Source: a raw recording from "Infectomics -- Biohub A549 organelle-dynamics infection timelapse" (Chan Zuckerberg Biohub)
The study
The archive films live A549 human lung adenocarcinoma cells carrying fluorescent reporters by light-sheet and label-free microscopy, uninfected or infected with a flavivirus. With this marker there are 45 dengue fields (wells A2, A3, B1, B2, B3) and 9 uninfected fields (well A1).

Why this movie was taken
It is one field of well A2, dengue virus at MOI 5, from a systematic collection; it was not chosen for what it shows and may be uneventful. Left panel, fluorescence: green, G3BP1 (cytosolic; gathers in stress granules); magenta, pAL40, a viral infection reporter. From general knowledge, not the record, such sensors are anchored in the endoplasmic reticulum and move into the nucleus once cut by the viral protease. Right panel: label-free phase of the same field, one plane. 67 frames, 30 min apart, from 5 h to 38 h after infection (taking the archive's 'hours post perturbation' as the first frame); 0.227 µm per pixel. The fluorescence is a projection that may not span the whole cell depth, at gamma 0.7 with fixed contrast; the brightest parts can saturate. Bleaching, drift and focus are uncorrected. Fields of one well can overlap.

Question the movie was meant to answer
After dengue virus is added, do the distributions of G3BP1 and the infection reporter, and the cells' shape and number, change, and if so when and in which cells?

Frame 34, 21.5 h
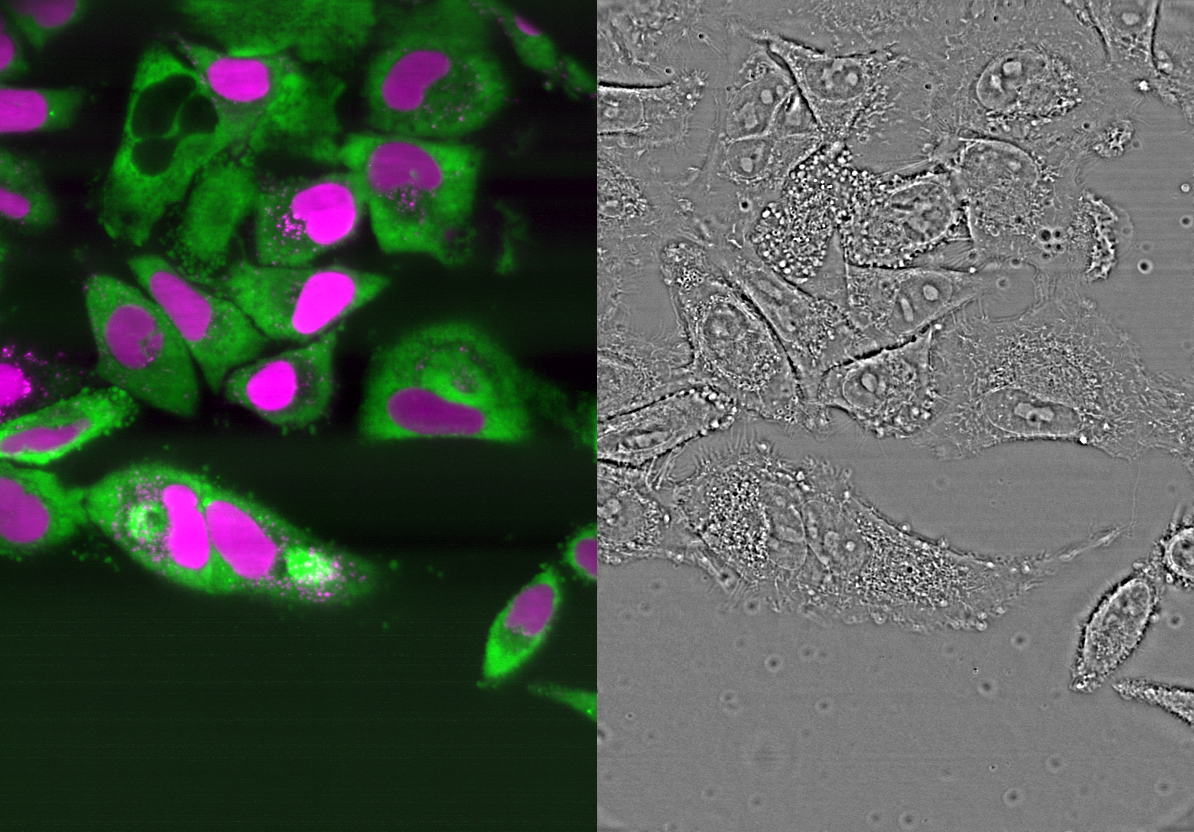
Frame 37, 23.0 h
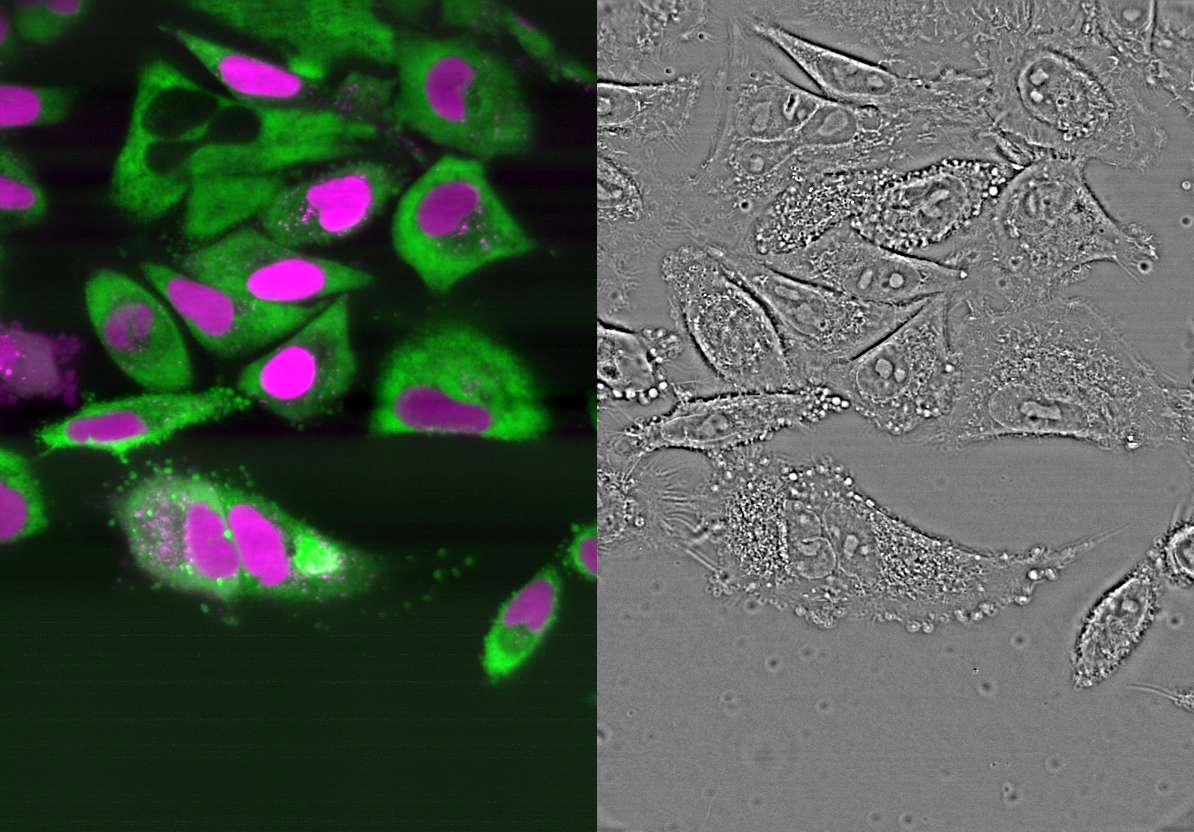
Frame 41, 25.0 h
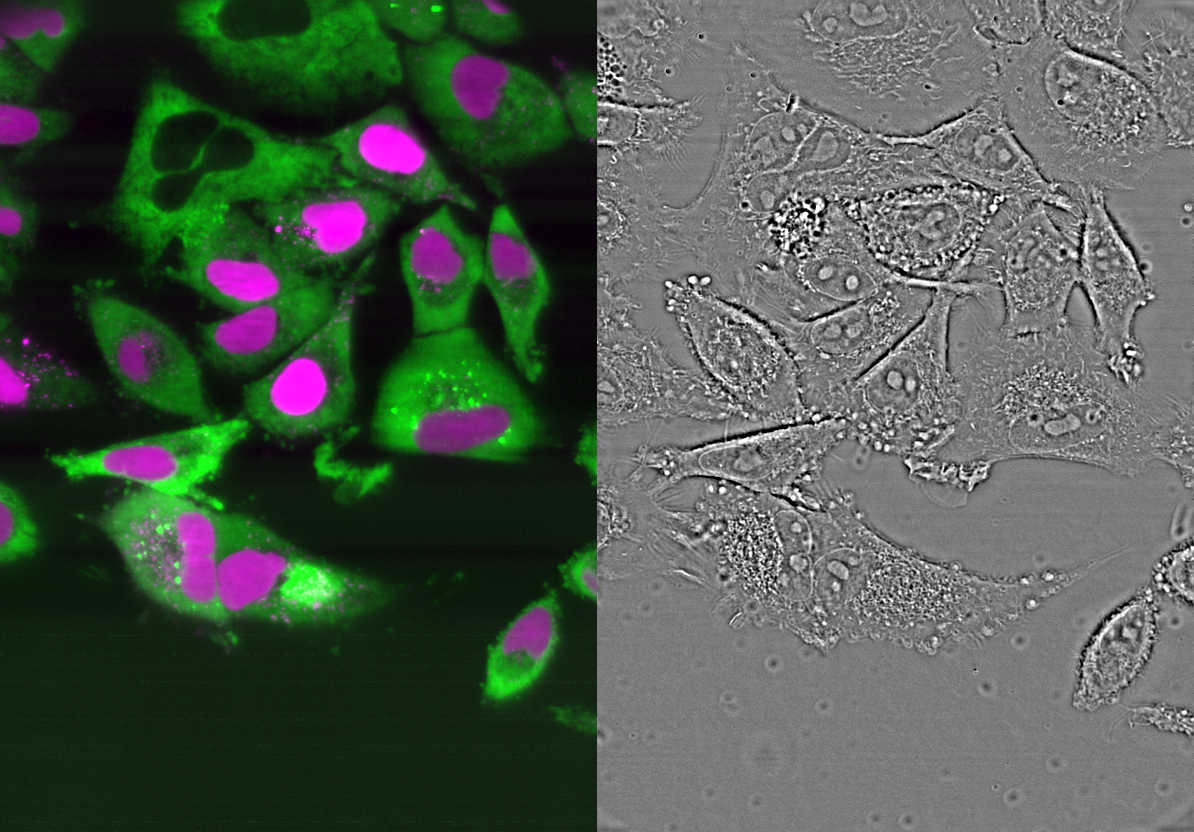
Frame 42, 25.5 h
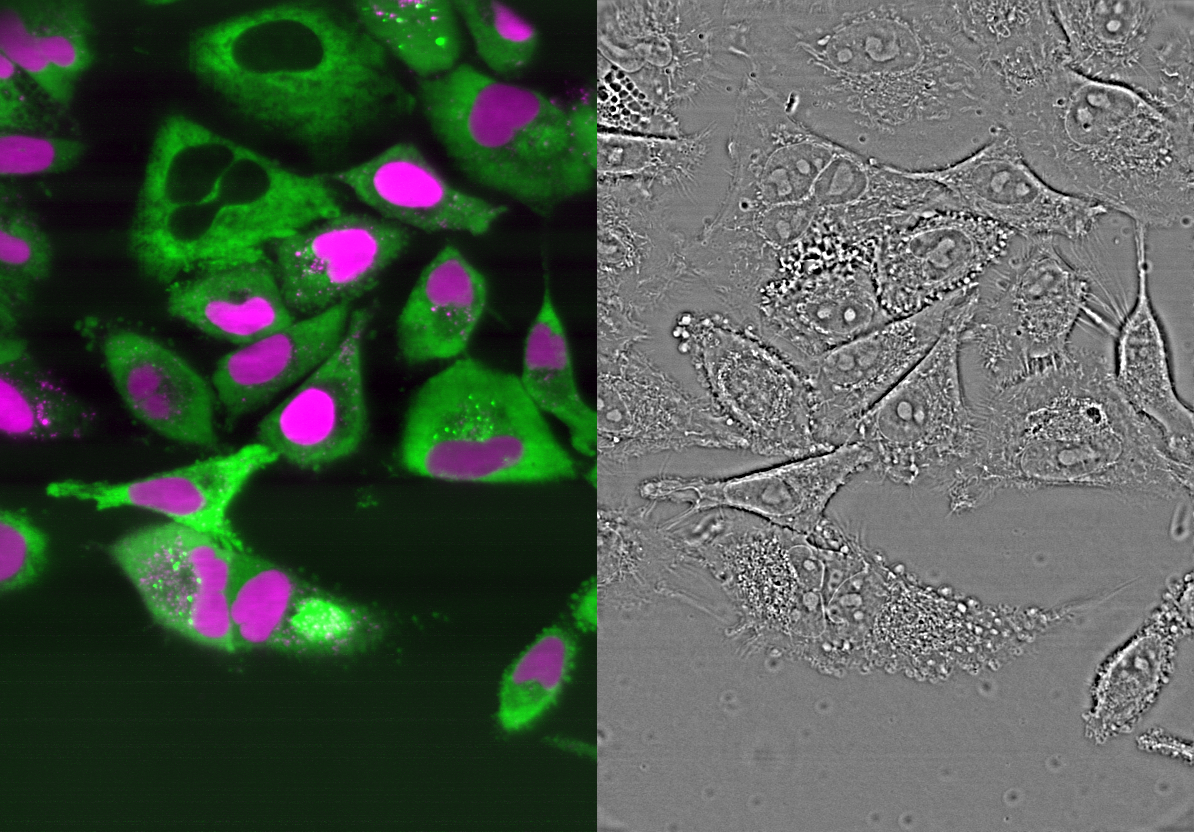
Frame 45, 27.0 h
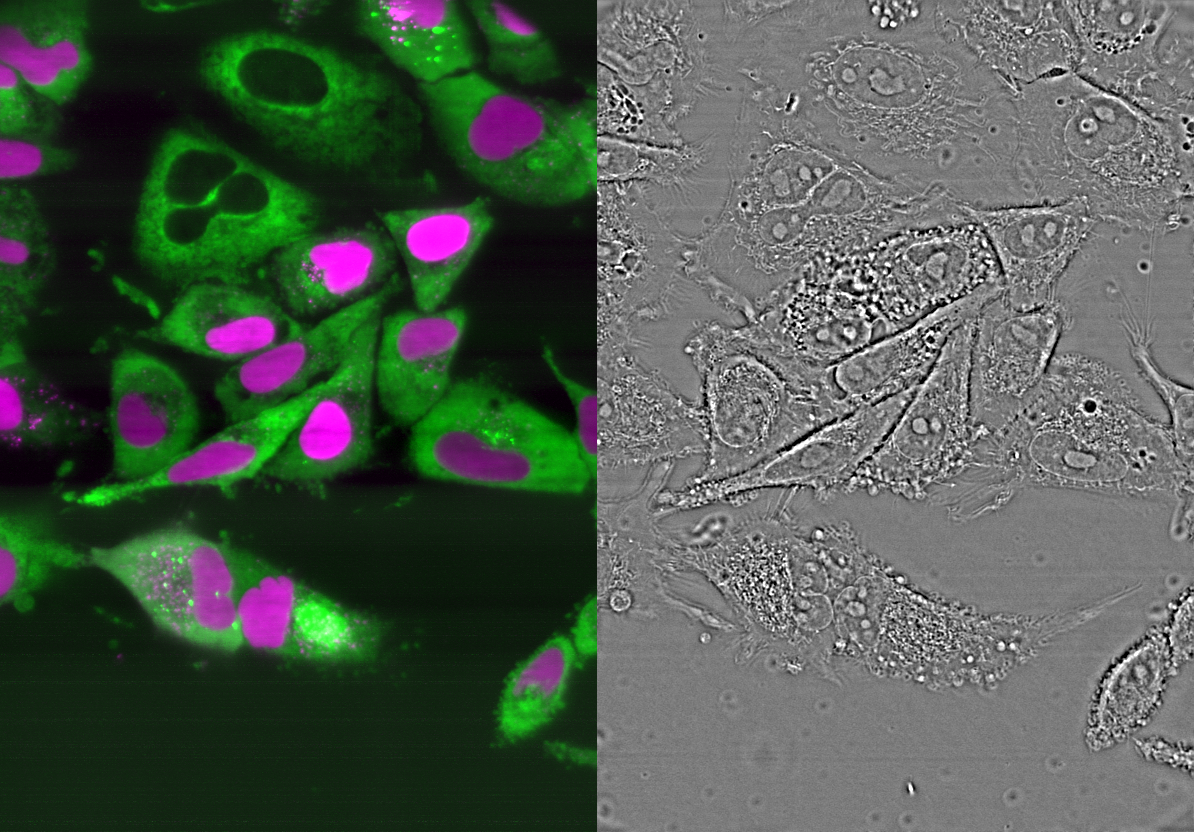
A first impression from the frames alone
One cell loses nuclear compartmentation in two steps about 8 h apart and stays spread for hours after each. Frames: between 21.5 and 22.5 h the G3BP1 ring goes, bulk G3BP1 fades, and diffuse sensor rises in the cytoplasm while G3BP1 is still kept out of the nucleus. At 30-30.5 h the sensor disperses and G3BP1 is no longer excluded. The cell stays attached and spread until it fragments by 34.5 h, then loses both reporters. The touching right cell, with a similar sensor history, keeps its nucleus filled to 38 h. Inference: the first step could be failing nuclear import or selective pore leak that passes the small cleaved sensor but not G3BP1, perhaps with partial loss of cytosol; the second could be envelope rupture. Flaviviruses are known to disturb nuclear pore components, so slow pore damage is plausible. A cell living about four hours with a failed nuclear barrier is not ordinary abrupt apoptosis.

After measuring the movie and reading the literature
A dying infected cell's nucleus leaks by stages
In one dengue-exposed cell, the infection sensor partly spilled out of the nucleus about 12 hours before the cell broke up, while G3BP1 was mostly kept out until about 8 hours later, and the cell stayed flat and attached throughout.

The tests that would settle this could not be run: raw volumes, pore or lamin marker, caspase reporter, inert proteins of known size, and an uninfected control whose sensor is nuclear. What follows rests on one cell and its neighbour.

A healthy nucleus retains its own proteins and excludes most cytosolic ones. In the left cell of a touching pair this separation fails. Until 21.5 h the sensor fills the nucleus to saturation and G3BP1 is almost absent. Between 21.5 and 23.5 h nuclear sensor falls to 607 from a clipped 979 or more, and diffuse sensor rises in the cytoplasm. The nucleus keeps its size and phase outline. The neighbour keeps its nuclear sensor with no cytoplasmic rise, so bleaching, focus or display cannot explain the difference.

G3BP1 stays largely out at that time. Its nuclear ratio drifts from about 0.05 to 0.15, 0.3 and 0.57 by 30 h, then reaches about one at 30.5-31 h, with nucleoli standing out dark. The neighbour stays at 0.03-0.08. The drift before 30 h is weaker evidence: a projection includes cytoplasm above and below the nucleus, and an A3 nucleus that still held its sensor read 0.27-0.53. Entry by 31 h is hard to attribute to projection. Against a simple one-way leak, sensor partly returned to the nucleus near 24.5-25.5 h. Against the first reader, bulk G3BP1 did not fade. The cell stays attached for 12 h after the first event and about 4 h after G3BP1 fills the nucleus, then is a blebbed remnant at 34.5 h.

The slow sequence was seen in 0 of 3 other infected movies. One A3 cell lost both barriers within 30 min and stayed spread for at least 3 h; a B1 cell spilled sensor while contracting. The uninfected movie cannot test it, so dependence on dengue is unknown.

The G3BP1 cluster near the nucleus vanished in the same interval as the sharp sensor drop (934 to 423), but it had dimmed once before, and cytoplasmic sensor was already creeping up. I treat the link as a lead only.

The best reading is staged failure of nuclear retention before death. Mechanism is untested. Early nuclear leakiness in apoptosis is already reviewed (PMC7184752), so 'not ordinary apoptosis' is too strong; only the duration is unusual. Dengue alters nucleoporins (PMC7354628), but the equally sensor-positive neighbour argues against that alone. No paper accompanies the data. What remains new is one example of an interval of about 8 h between the two cargoes.

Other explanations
The first three are possible causes within the best explanation, none tested.
1. Slow apoptosis with caspase- or Bax/Bcl-2-family nuclear permeabilisation (about 50%). For: blebbed end; published early leakiness to a 104-kDa protein and discharge of nuclear proteins (PMC7184752). Against: 12 h is long.
2. Viral protease damage to nucleoporins as direct cause (about 15%). For: PMC7354628. Against: the sensor-positive neighbour stays intact.
3. Loss of import alone without wider pores (about 15%). For: first event spares most G3BP1 exclusion; partial return fits fluctuating import. Against: cannot explain G3BP1 entry later.
Alternatives to it:
4. Transient envelope rupture at the first event (about 12%). For: nucleus indents from frame 35; partial return at 40-42 could be repair. Against: G3BP1 stays largely excluded. Rupture at 51-53 is likelier.
5. Projection, thickness or focus producing the whole pattern (about 5%). Against: opposite changes in two compartments, stable neighbour, dark nucleoli. It could explain the early part of the G3BP1 rise.
6. Plasma-membrane rupture at the first event (about 5%). Against: bulk G3BP1 unchanged. The 20% apparent sensor loss is for it.
7. Mitosis (about 1%). Against: flat, no figure, no division.

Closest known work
Nearest: PMC7184752 (opened, keyword passages): review of nuclear envelope permeabilisation in apoptosis, with early leakiness, 104-kDa influx, redistributed transport factors and Bax-driven discharge of nuclear proteins. Same: barrier failure before death. Left as new: only the long interval (about 8 h) between the two cargoes in one dengue-exposed attached cell.
PMC7354628 (opened, keyword passages; abstract): Nup153, Nup98, Nup62 altered in dengue infection, NS2B3 implicated. Different: no live permeability or cell fate in the passages read.
PMC9640912 (opened, keyword passages): live dengue protease reporter moving from ER to nucleus over 20 h. Different: later escape not reported in the passages read.
PMC4471892 (not opened; search result): review of picornaviruses and nuclear functions.

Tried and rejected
Near-nucleus ring for cytoplasmic sensor: contaminated by nuclear glow before the first event (85-180), replaced by an off-nucleus region, which crashed after frame 51 and gave tiny areas at 42-43. Scan for grey cytoplasm: before about 15 h, and in the uninfected well, it fires on uncleaved sensor, so it works only late in infected fields. The 31-38 h grey cell at upper right rounded and regained a bright nucleus, so it is a division-like event and not a repeat. Grey blobs in B2 are shrunken remnants or a brief rounded cell.

